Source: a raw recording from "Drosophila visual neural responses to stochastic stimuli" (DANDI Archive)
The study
The authors alter ion channel expression in single cell types of the fly motion-detection circuit and ask how the timing of inputs to the direction-selective T4 and T5 cells relates to their speed tuning. Tm3 is an excitatory medulla input to T4 (light edges).

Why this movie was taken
It belongs to a set of Tm3 recordings from manipulated and control flies. Here a living female Drosophila overexpresses the potassium channel slowpoke in Tm3. Tm3 neurons in the optic lobe express GCaMP6f (brighter when calcium rises), imaged by two-photon at 930 nm during a visual-stimulus session; what was shown in this clip, and when, is not stored. One grey fluorescence panel, 195 frames, 0 to 59.69 s at the stated 13 Hz (a series header says 3 Hz, taken as an error), each averaging 4 raw frames, so fast changes are blurred. Fixed contrast, 1 px smoothing, enlarged 2x; scale not recorded; the view may be rotated or mirrored. Frames appear already motion-corrected; 101 raw frames were shifted back, so black margins and jumps can be artefacts. Horizontal stripes or uniform flicker are probably stray stimulus light.

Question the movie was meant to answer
How does calcium fluorescence in Tm3 neurons vary over time and across the field during the visual-stimulus session in a slowpoke-overexpressing fly?

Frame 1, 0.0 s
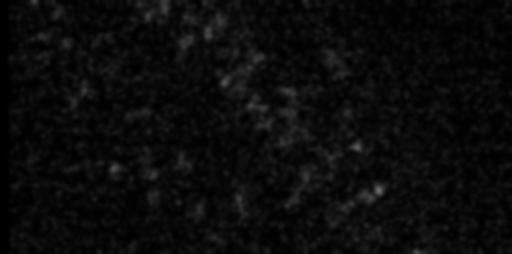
Tm3 neurons appear to be at low calcium here, with GCaMP6f fluorescence barely above noise in most of the field. The signal is confined to small, faint patches, a loose oblique band through the middle and scattered spots on either side. These are probably pieces of columnar Tm3 arbors cut by the imaging plane, with the bands following medulla layers, though one dim frame cannot assign layers or separate cells. The few brighter spots could hold more calcium or simply more indicator or membrane.

From other work, each Tm3 cell has its body in the medulla cortex and sends a neurite through the medulla into the lobula. L1 and other lamina neurons supply its upper arbors. L1 hyperpolarises when light increases, releasing less inhibitory glutamate, so Tm3 depolarises and calcium enters. Deeper in the medulla, in layer M10, Tm3 excites T4 dendrites, which compare its timing with that of neighbouring inputs to compute motion.

Slowpoke is a BK potassium channel opened by depolarisation and calcium together. Extra copies should speed repolarisation and perhaps shrink or shorten calcium transients, shifting the timing T4 receives. The movie can show where and when Tm3 calcium rises, but without a control or stimulus record it cannot isolate slowpoke's effect.

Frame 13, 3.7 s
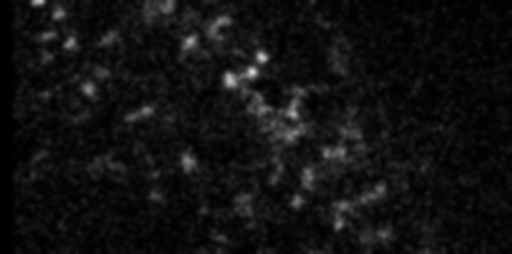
Tm3 calcium probably rises in many arbors together, falls back, then rises again. The fluorescence stays low until about 1.8 s, climbs by 2.5 s, drops by 3.1 s and is strongest now. The same pieces brighten both times: three bead-like swellings on the central band, the branched stretch beside them, and scattered spots on both sides. The nearly unlabelled tissue on the far side stays dark, so stray stimulus light alone is a poor explanation, but a small focus shift could also make these arbors brighter and sharper together.

A shared input would explain the synchrony: light increments across many columns would release Tm3 from L1 inhibition, and calcium would enter at the swellings, which are probably synaptic varicosities. GCaMP6f can decay within the roughly 0.6 s seen here, so the drop need not reflect extra slowpoke. One spot that stood out at the start has faded while its neighbours brightened, so not every arbor follows the shared rise.

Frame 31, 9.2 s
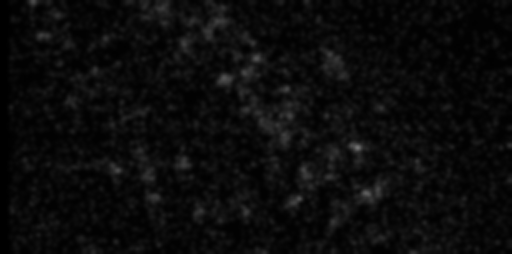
Tm3 arbors probably keep calcium raised for about two seconds, then return together to a low state. The three swellings on the central band stay high from 3.7 to 5.5 s, with one shallow dip at 4.3 s, and lose most of their signal by 5.8 to 6.2 s, along with the adjoining branches and most scattered spots. All stay near their resting level through 9.2 s. Because GCaMP6f usually decays within a few hundred milliseconds, the bright phase suggests sustained or closely repeated calcium entry. Its end would fit L1 inhibition returning as light falls, or Tm3 adapting to steady light; the missing stimulus record leaves this open. Extra slowpoke evidently does not prevent prolonged signals, but its effect on their length cannot be judged.

The fall is uneven. A spot beyond the lower part of the band becomes brighter as the swellings dim and keeps that signal through 9.2 s, while the faint patch on the band's far side hardly changes throughout. The spot may belong to columns driven later or by the opposite light change, but a small focus shift could contribute, since thin processes below the band come into view now.

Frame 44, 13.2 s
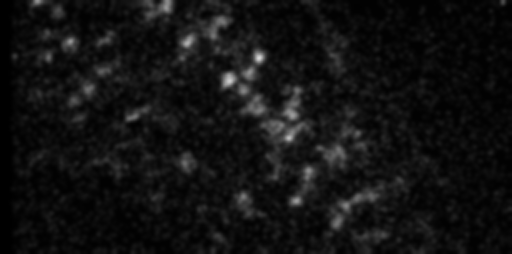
Tm3 arbors probably stay at low calcium until about 11.1 s, then begin a second shared activation. The swellings on the central band and the adjoining branches brighten modestly at 11.4 s, slip back gradually through 12.6 s, and rise sharply by 13.2 s together with spots on both sides of the band. This recalls the small rise, dip and larger rise seen from 2.5 to 3.7 s, though the small and large rises are now about 1.8 s apart instead of 1.2 s. A recurring visual stimulus releasing many Tm3 cells from L1 inhibition would explain the return about 9 to 9.5 s later, but two episodes do not prove a period. With extra slowpoke, the arbors can evidently still be recruited again after about five quiet seconds.

One spot beyond the lower band, bright through the quiet seconds, is fading into its surroundings as the others rise. This could be opposing or delayed activity in other columns, but Tm3 normally responds to light increments, so some change of focus is also possible and may exaggerate the rise elsewhere.

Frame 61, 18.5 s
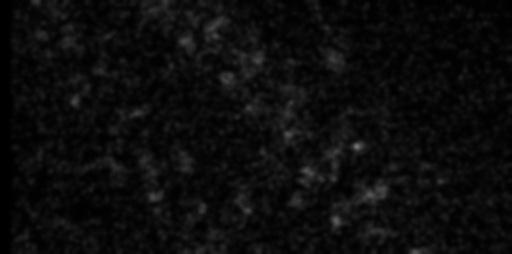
Tm3 arbors probably hold raised calcium until about 14.5 s, drop by 15.1 s, recover partly from 15.4 to 16.6 s, then return to a low state by 17.2 s that lasts through 18.5 s. The central swellings, adjoining branches and many scattered spots follow this course, which fits shared drive returning in weaker form, perhaps with L1 inhibition lifting again as light fluctuates. Adaptation could make the recovery smaller. The first episode had only a shallow dip before it ended, so the two episodes differ in detail even if both answer a returning stimulus.

The recovery also changes place. The swellings and branches regain most at 16.0 s, whereas at 16.6 s the arbors at the band's upper end and a large near-side spot brighten most, the near-side spot to its highest level so far. These arbors may serve columns driven later. A spot beyond the lower band also brightens as the swellings fade and stays visible after them, as it did when the first episode ended; late drive or a recurring focus shift could explain that.

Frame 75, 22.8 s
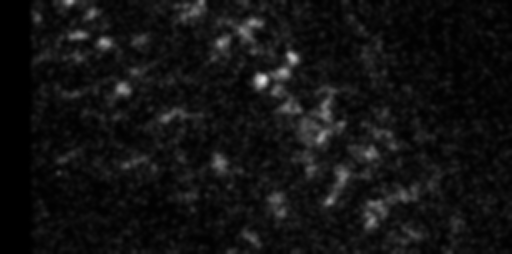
Tm3 arbors probably stay at low calcium until about 22.5 s, then enter a third shared activation. The central swellings and adjoining branches barely exceed their resting level at 22.2 s, then more than double by 22.8 s with many spots and thin processes on the near side of the band. The strong rise follows those at 3.7 and 13.2 s by similar gaps, about 9.5 s, and each active spell has been followed by about five quiet seconds. This timing favours recurring drive, probably light increments relieving L1 inhibition, even if the response differs in detail. The earlier small rise and dip are not clear this time.

The whole field jumps sideways near 20 s together with its black margin, so this is an alignment step and not tissue deforming, and the blur at 20.0 s comes from averaging across it. The rise begins well after that step, with the arbors in a stable position, so the jump cannot explain it. The faint far-side patch does not brighten. With extra slowpoke, Tm3 can evidently still be recruited repeatedly.

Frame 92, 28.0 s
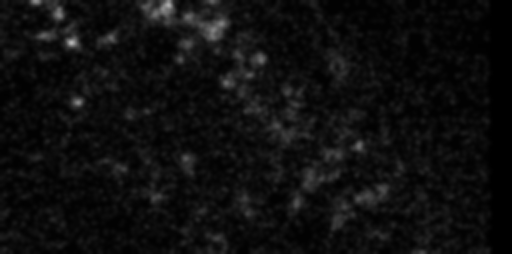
Tm3 arbors probably go through a stepwise decline, then their strongest calcium rise so far, this time centred on one stretch of tissue. Fluorescence peaks at 22.8 to 23.1 s, falls by 23.4 s, recovers at 24.6 s and is nearly at rest by 25.2 s. Most arbors rise together at 25.8 s. By 26.2 s the central swellings and the arbors around the upper end of the band, with nearby near-side spots, are so bright that the display clips, while the lower band rises only to about its 22.8 s level. The swellings keep their sharpness and position, so a focus shift alone is unlikely.

Columns are laid out retinotopically, so light increments confined to part of the visual field could drive these Tm3 cells hardest. The surge falls within the active spell that began at 22.8 s, and comes 9.5 s after the weaker upper-arbor rise at 16.6 s, so local drive may be returning late in each spell.

The swellings fall first and are less than half their peak by 27.1 s. The upper arbors stay bright through 27.4 s and remain above their 25.2 s level at 28.0 s. Because GCaMP6f usually decays faster, this suggests calcium entry continuing there, or slow clearance, despite extra slowpoke. The far-side patch stays steady and does not join; it may be a cell body or other part that mainly shows resting indicator.

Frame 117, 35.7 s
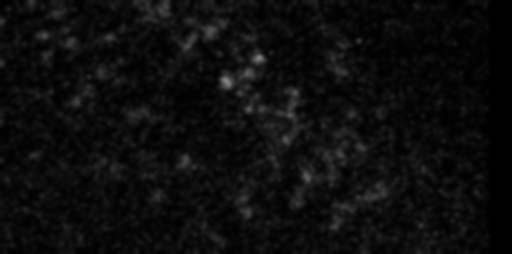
Tm3 arbors probably finish their decline from the strong rise, rest, and then begin another active spell that is weak and patchy. The upper arbors reach their resting level by about 29 s and the central swellings stay low through 31.4 s, so the raised state clears within about 3 s of the peak even if entry or clearance was prolonged.

From 31.7 s the arbors start to rise again, with a spot at the end of the lower band brightening first, at 32.0 s. At 32.9 and again at 33.5 s the near-side spots beside the upper band reach three to four times their resting signal and the upper arbors rise with them, while the swellings gain less. At 35.1 s the order reverses: the swellings briefly reach more than twice their resting level as the upper arbors stay modest. They then hold a moderate level through 35.7 s. Separate groups rising at different moments suggests local drive reaching different columns in turn, probably as light increments ease L1 inhibition, and argues against a focus shift shared by the whole field.

This spell starts about 9 s after the one at 22.8 s, so recurring drive still fits, with a weaker response this time.

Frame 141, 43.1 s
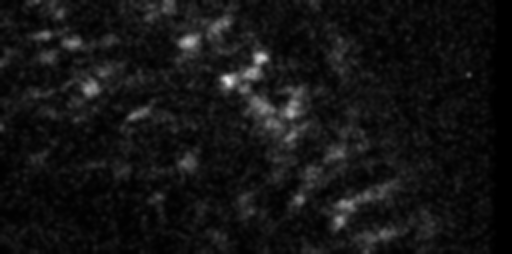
Tm3 arbors probably pass through a brief, uneven calcium rise and several quiet seconds, then enter another broad activation. From 36.6 to 37.2 s the arbors at the band's upper end and several near-side spots brighten while the central swellings, moderately raised just before, fall back, so local drive may be reaching some columns after others. By 38.2 s nearly all are dim, and they stay low through 42.5 s. The swellings, adjoining branches, near-side spots and lower-band processes then brighten together from 42.8 to 43.1 s.

Light increments relieving L1 inhibition across many columns would explain this wider recruitment, which still occurs with extra slowpoke. The onset comes about 20 s after the one at 22.8 s, with another active spell between them, and again ends about five quiet seconds. The timing fits a stimulus cycle of roughly 10 s; single onsets vary by about a second because different arbors answer at different points in each spell.

The faint far-side patch again does not join. Some processes look elongated and the tissue has shifted slightly, so movement or focus may contribute to the apparent rise.

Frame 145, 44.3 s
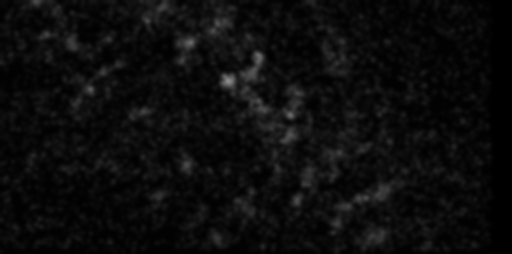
Tm3 arbors probably lose calcium in two steps as this activation weakens. Much of the lower band, and an elongated process on the near side, weaken between 43.1 and 43.7 s. The central swellings dip but stay fairly bright through 44.0 s, then drop sharply by 44.3 s along with the adjoining branches and most near-side spots, though they are still well above their resting level. Drive may weaken earlier in some columns than in others, as L1 inhibition returns where light falls. The last drop, over about 0.3 s, is fast but within GCaMP6f's usual decay, so it need not reflect slowpoke. A curved process appears beside a near-side spot just then, so a focus shift may steepen it.

A thin process on the band's far side is visible from 43.4 to 44.0 s and runs past the far-side patch, and the patch keeps its faint signal at 44.3 s. The process has been easiest to see when the arbors are active, so it may carry some calcium signal itself. The patch could be a cell body, where calcium signals are often weaker.

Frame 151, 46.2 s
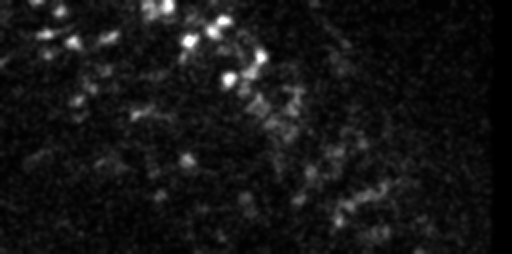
Tm3 arbors probably pass through a brief calcium rebound, fall close to rest, and then enter a strong activation concentrated around the upper end of the band. The central swellings and adjoining branches brighten at 44.6 s to nearly their 43.1 s level, and nearly all arbors are dim by 45.2 s. They recover together through 45.8 s, the swellings again reaching more than twice their resting signal. Within the next 0.3 s, the central swellings, the upper arbors and the nearby near-side spots rise steeply, while the adjoining branches and lower band hardly change.

This split argues against uniform stray light. It recurs 20 s after the similar surge at 26.2 s, which also followed a broad activation, a partial recovery and a trough. Light increments may therefore be releasing the same columns from L1 inhibition in much the same order. Alternatively, these varicosities may respond more strongly to shared drive. More indicator alone is a weak explanation, since the upper arbors rest no brighter than the lower band. Focus could contribute, though the swellings keep their positions. With extra slowpoke, Tm3 can evidently still produce a large calcium signal about a second after falling to a low state.

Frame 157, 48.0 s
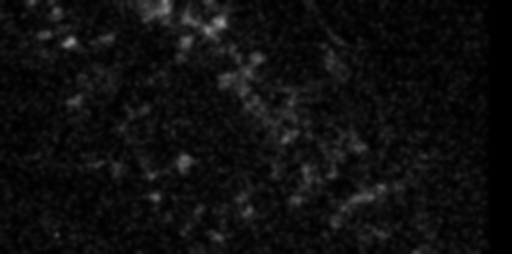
Tm3 arbors probably pass their calcium peak and fall toward rest, with the central swellings declining before the arbors at the band's upper end. The swellings stay bright through 46.5 s and weaken from 46.8 s, when the upper arbors and neighbouring near-side spots are at their strongest. Those fade through 47.1 and 47.7 s and still carry about twice their resting signal at 48.0 s. This order, seen also after 26.2 s, would fit excitation moving across retinotopic columns, with L1 inhibition returning earlier in some than others, but the upper arbors clip on the display, which could hide an earlier start to their decline.

The fall takes over a second, slower than the 0.3 s drop at 44.3 s. Since the indicator and slowpoke level are the same, the difference probably reflects drive that tapers or ends at staggered times.

The swellings were about three times as bright as the adjoining branches at 46.2 to 46.5 s, but only about one and a half times at 48.0 s, which is also their ratio at rest. Extra indicator alone therefore does not explain their larger rise; stronger local drive or responsiveness fits better, though some blurring allows a focus change.

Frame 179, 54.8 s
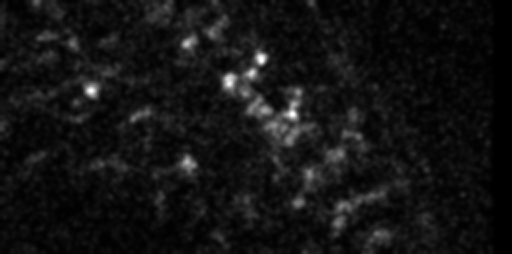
Tm3 arbors probably clear the last calcium from the previous activation, stay low, recover slightly and then enter a new activation centred on a different stretch of tissue. The upper arbors fade to rest by 49.2 s and the central swellings stay weak through 51.1 s. A modest active phase follows from 51.4 to 53.5 s, in which a spot at the lower end of the band more than doubles by 52.0 s, close to its strongest earlier level, while the swellings gain about half. Both sag by 54.2 s. The swellings then rise steeply by 54.8 s with the adjoining branches and a near-side spot that was faint just before.

Most of the band's upper end, which dominated around 46.8 s, now gains little, and the lower-end spot stays below its 52.0 s level. This changing pattern favours local drive, probably light increments relieving L1 inhibition in different columns, over fixed differences in indicator or responsiveness. The renewed activity begins about 9 s after the last broad onset, again fitting a cycle of roughly 10 s. Thin near-side processes sharpen, so focus may exaggerate the contrast. With extra slowpoke, Tm3 can still be strongly recruited after several quiet seconds.

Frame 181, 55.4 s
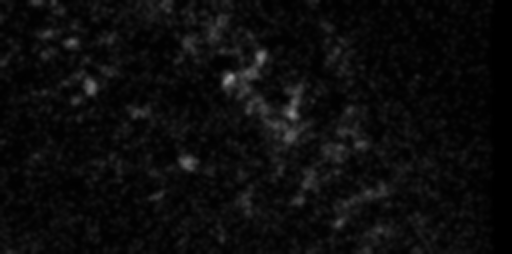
Tm3 arbors are probably losing calcium as this activation ends, most of them slightly ahead of the central swellings. The adjoining branches, near-side spots and lower-band process weaken by 55.1 s, while the two brightest swellings hold most of their signal and fall clearly only by 55.4 s. The activation was therefore brief at its strongest, and the roughly 0.6 s decline is within GCaMP6f's usual decay, so it gives no sign of slowpoke's effect.

L1 inhibition returning as light falls could end the drive, reaching some columns earlier than others. Alternatively, the swellings may have started with more calcium and take longer to clear it, and near-saturation of the display could hide an earlier start to their fall. A similar order, with the lower band before the swellings, appeared from 43.1 to 44.3 s.

The far-side patch keeps its faint signal as the others dim, which argues against a uniform loss of light. The arbors are also blurrier at 55.4 s, so focus may steepen the last drop.

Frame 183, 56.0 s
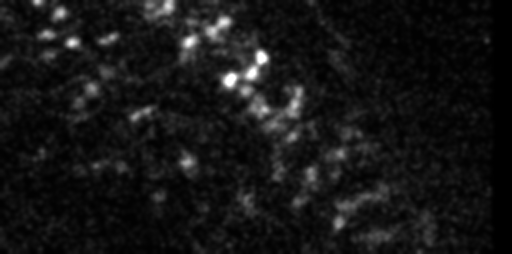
Tm3 arbors probably fall to a partly raised level at 55.4 to 55.7 s, then enter a strong new activation within about 0.3 s. The swellings at 55.7 s are still more than half again above rest. By 56.0 s all three brighten until they clip, and the arbors at the band's upper end and the neighbouring near-side spots rise about threefold with them. The adjoining branches regain roughly their 54.8 s level, so they take part too, whereas the lower band gains modestly and a spot beyond it hardly changes.

Most of the upper arbors gained little at 54.8 s, so their recruitment now, about 1.2 s later, fits light increments reaching different columns and relieving L1 inhibition there. The pattern resembles those at 26.2 and 46.2 s, when the upper group also rose after an activation it had not dominated, though the gap was then about 3 s. A thin far-side process appears as well; calcium in that process or a small return of focus could explain it, but focus is unlikely to explain so local a rise.

With extra slowpoke, the swellings can evidently reload with calcium within a second of a partial fall.

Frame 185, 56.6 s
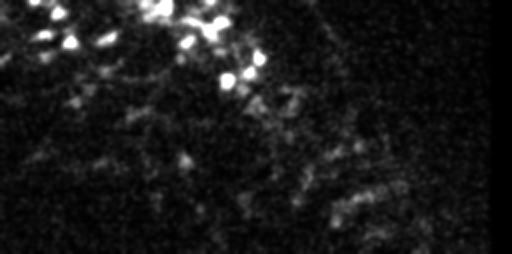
Tm3 arbors around the band's upper end probably keep gaining calcium while arbors farther down lose it, so this activation becomes more concentrated. Through 56.3 s and 56.6 s the upper arbors and neighbouring near-side spots brighten until many clip, and the central swellings stay clipped. Meanwhile the adjoining branches fade by about a third and parts of the lower band and an elongated near-side process weaken slightly. The process at the lower end holds its signal, and a spot beyond the lower band brightens late.

Simultaneous rise and fall argues against a uniform change in light. It would fit light increments relieving L1 inhibition in the upper columns as inhibition returns in others. The tissue shifts slightly, but the sharp swellings make focus an unlikely main cause. As at 46.8 s, the upper arbors lag the swellings, but this time no decline shows in the swellings, though clipping could hide one.

Late rises of the upper arbors near 16.6, 26.2, 37.2, 46.8 and 56.6 s are about 10 s apart, as expected if a stimulus cycle of that length reaches these columns toward the end of each active spell.

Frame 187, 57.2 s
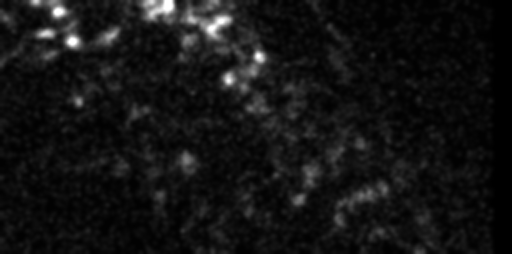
Tm3 arbors are probably past their calcium peak, and the central swellings lose signal ahead of much of the group at the band's upper end. The swellings begin to weaken by 56.9 s. By 57.2 s the middle one is close to the level of the nearby branches, while its two neighbours are still bright. A varicosity just below the upper arbors drops almost as far, yet the main upper cluster and several near-side spots stay strong, and the process at the lower end changes little.

This repeats the order near 46.8 s and would fit L1 inhibition returning to some columns before others. Neighbouring varicosities fall unequally, so they may belong to different Tm3 cells, or clipping may have hidden unequal starting calcium. Some spots soften, so focus may add to their loss. The gradual decline probably reflects tapering drive plus calcium clearance and GCaMP6f decay; slowpoke's share cannot be separated.

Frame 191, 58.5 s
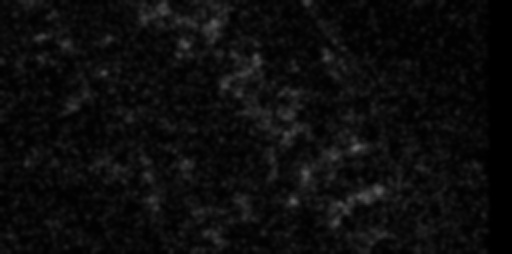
Tm3 arbors probably clear the rest of their calcium now, returning to a low state about 2.5 s after this activation began. The arbors at the band's upper end, the near-side spots and the two bright central swellings lose most of their signal by 57.5 to 57.8 s, then fade more slowly through 58.5 s. The signal above rest halves about every 0.3 s, a steep-then-shallow fall that calcium clearance and GCaMP6f decay would produce once L1 inhibition has returned, so tapering drive is less needed here than I suggested at 57.2 s. The upper arbors and swellings now fall together, and slowpoke's share still cannot be separated.

The process at the lower end of the band also falls, by about a third, to its usual resting level, so it had taken part weakly in the activation. It stands out at 58.5 s because its resting signal is visible. The far-side patch is unchanged, so the loss is not a uniform drop in light. A faint strand seems to join two swellings at 58.5 s, so they may belong to one arbor after all, though noise or focus could create it.

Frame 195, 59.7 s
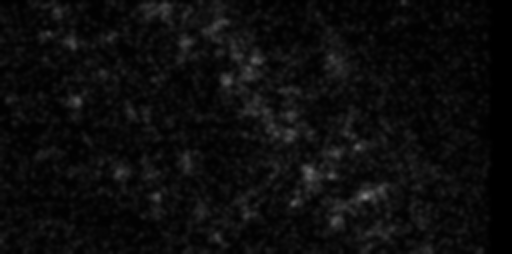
Tm3 arbors probably remain at low calcium through the end of the movie, with no new shared activation in the 1.2 s after the last one cleared. The central swellings, adjoining branches and upper arbors stay faint, and small spots in the lower band brighten and fade between neighbouring views without a consistent direction, as expected from few photons and slight movement. This quiet state would fit L1 inhibition holding Tm3 down, or simply no effective light increment in these columns. It also falls where the roughly 10 s cycle of earlier spells predicts a pause.

The process at the lower end of the band stays at its resting level, so it now probably reflects indicator or resting calcium more than recent excitation. The thin far-side process is fainter than during the activation while its neighbouring patch is steady; falling calcium in the process or a small focus change could explain this. The strand between two swellings does not persist, so I should not use it to assign them to one arbor.

With extra slowpoke, Tm3 returns to this low state after repeated, regionally different activations, but only controls could show whether the channel altered their size or timing.

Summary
Tm3 neurons normally signal light increments: light hyperpolarises L1, relieving its inhibition of Tm3, and calcium enters at varicosities that pass excitation on, including to T4. This movie shows only the calcium. Tm3 arbors alternated between active spells of about four to seven seconds and quiet spells of about three to five, with an average cycle near 10 s. Activity ran from about 2.5 to 5.8, 11.4 to 16.9, 22.8 to 28, 31.7 to 37.5, 42.8 to 48 and 51.4 to 58 s. Each spell held several shorter rises. Some were broad, as at 3.7 to 5.5, 13.2, 22.8 and 43.1 s. Others were local: the swellings and the arbors at the band's upper end surged at 26.2, 46.2 to 46.8 and 56.0 to 56.6 s, the near-side and upper arbors rose at 32.9 to 33.5 and 37.2 s, and the swellings and adjoining branches dominated at 54.8 s. A repeated visual stimulus with pauses, reaching different retinotopic columns in turn, probably explains the pattern. With extra slowpoke, Tm3 still activates repeatedly, but any change in size or timing needs controls.

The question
The movie answers this partly. Tm3 fluorescence varies strongly over time, cycling at about 10 s. The swellings rise to about two and a half to three times their resting signal in the broad activations and at least five times at 56.6 s, where the display clips. Clear low states include 6.5 to 11.1, 17.2 to 22.5, 29 to 31.4, 38.2 to 42.5 and 59.7 s. It also varies across the field: at 22.8 s many arbors are raised, whereas by 56.6 s the upper arbors gain while the adjoining branches fade. The far-side patch is steady and tissue-free background shows no 10 s cycle, arguing against stray light. The sideways jumps near 20 and 27.7 s are alignment steps; focus, clipping and frame averaging still limit measurement. Without stimulus times, these changes cannot be tied to particular stimuli, and without matched controls, not to slowpoke.

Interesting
1. The activity recurs about every 10 s, and the sequence at 22.8 to 28 s returns almost peak for peak 20 s later. A cycle of the same length is strong in another slowpoke fly and in an unmanipulated control fly of this dataset, and weaker in two more of the five others, so it is very probably set by the stimulus and not by slowpoke or a private rhythm. Confidence is high for the cycle, moderate for its cause. Test: align traces with stimulus logs and record in darkness.

2. The upper arbors peak later than the swellings, by about 0.8 s on average over the cycle, clearly after 26.2 and near 46.8 and 57.2 s. Excitation may move across columns, or responses may differ between varicosities. Confidence is moderate, because clipping hides peaks. Test: use unclipped, faster imaging, map receptive fields, and reverse the stimulus direction.

3. A spot beyond the lower band brightens late in most spells and stays bright into the pause, as from 6.5 to 10.5 s, while the far-side patch stays constant and the lower-end process joins only weakly. The spot may be driven late or by the opposite light change, or a focus shift may follow the cycle; the patch may be a cell body. Confidence is low. Test: co-express a calcium-insensitive red marker, collect a z-stack, and compare normalised responses in control and slowpoke flies.

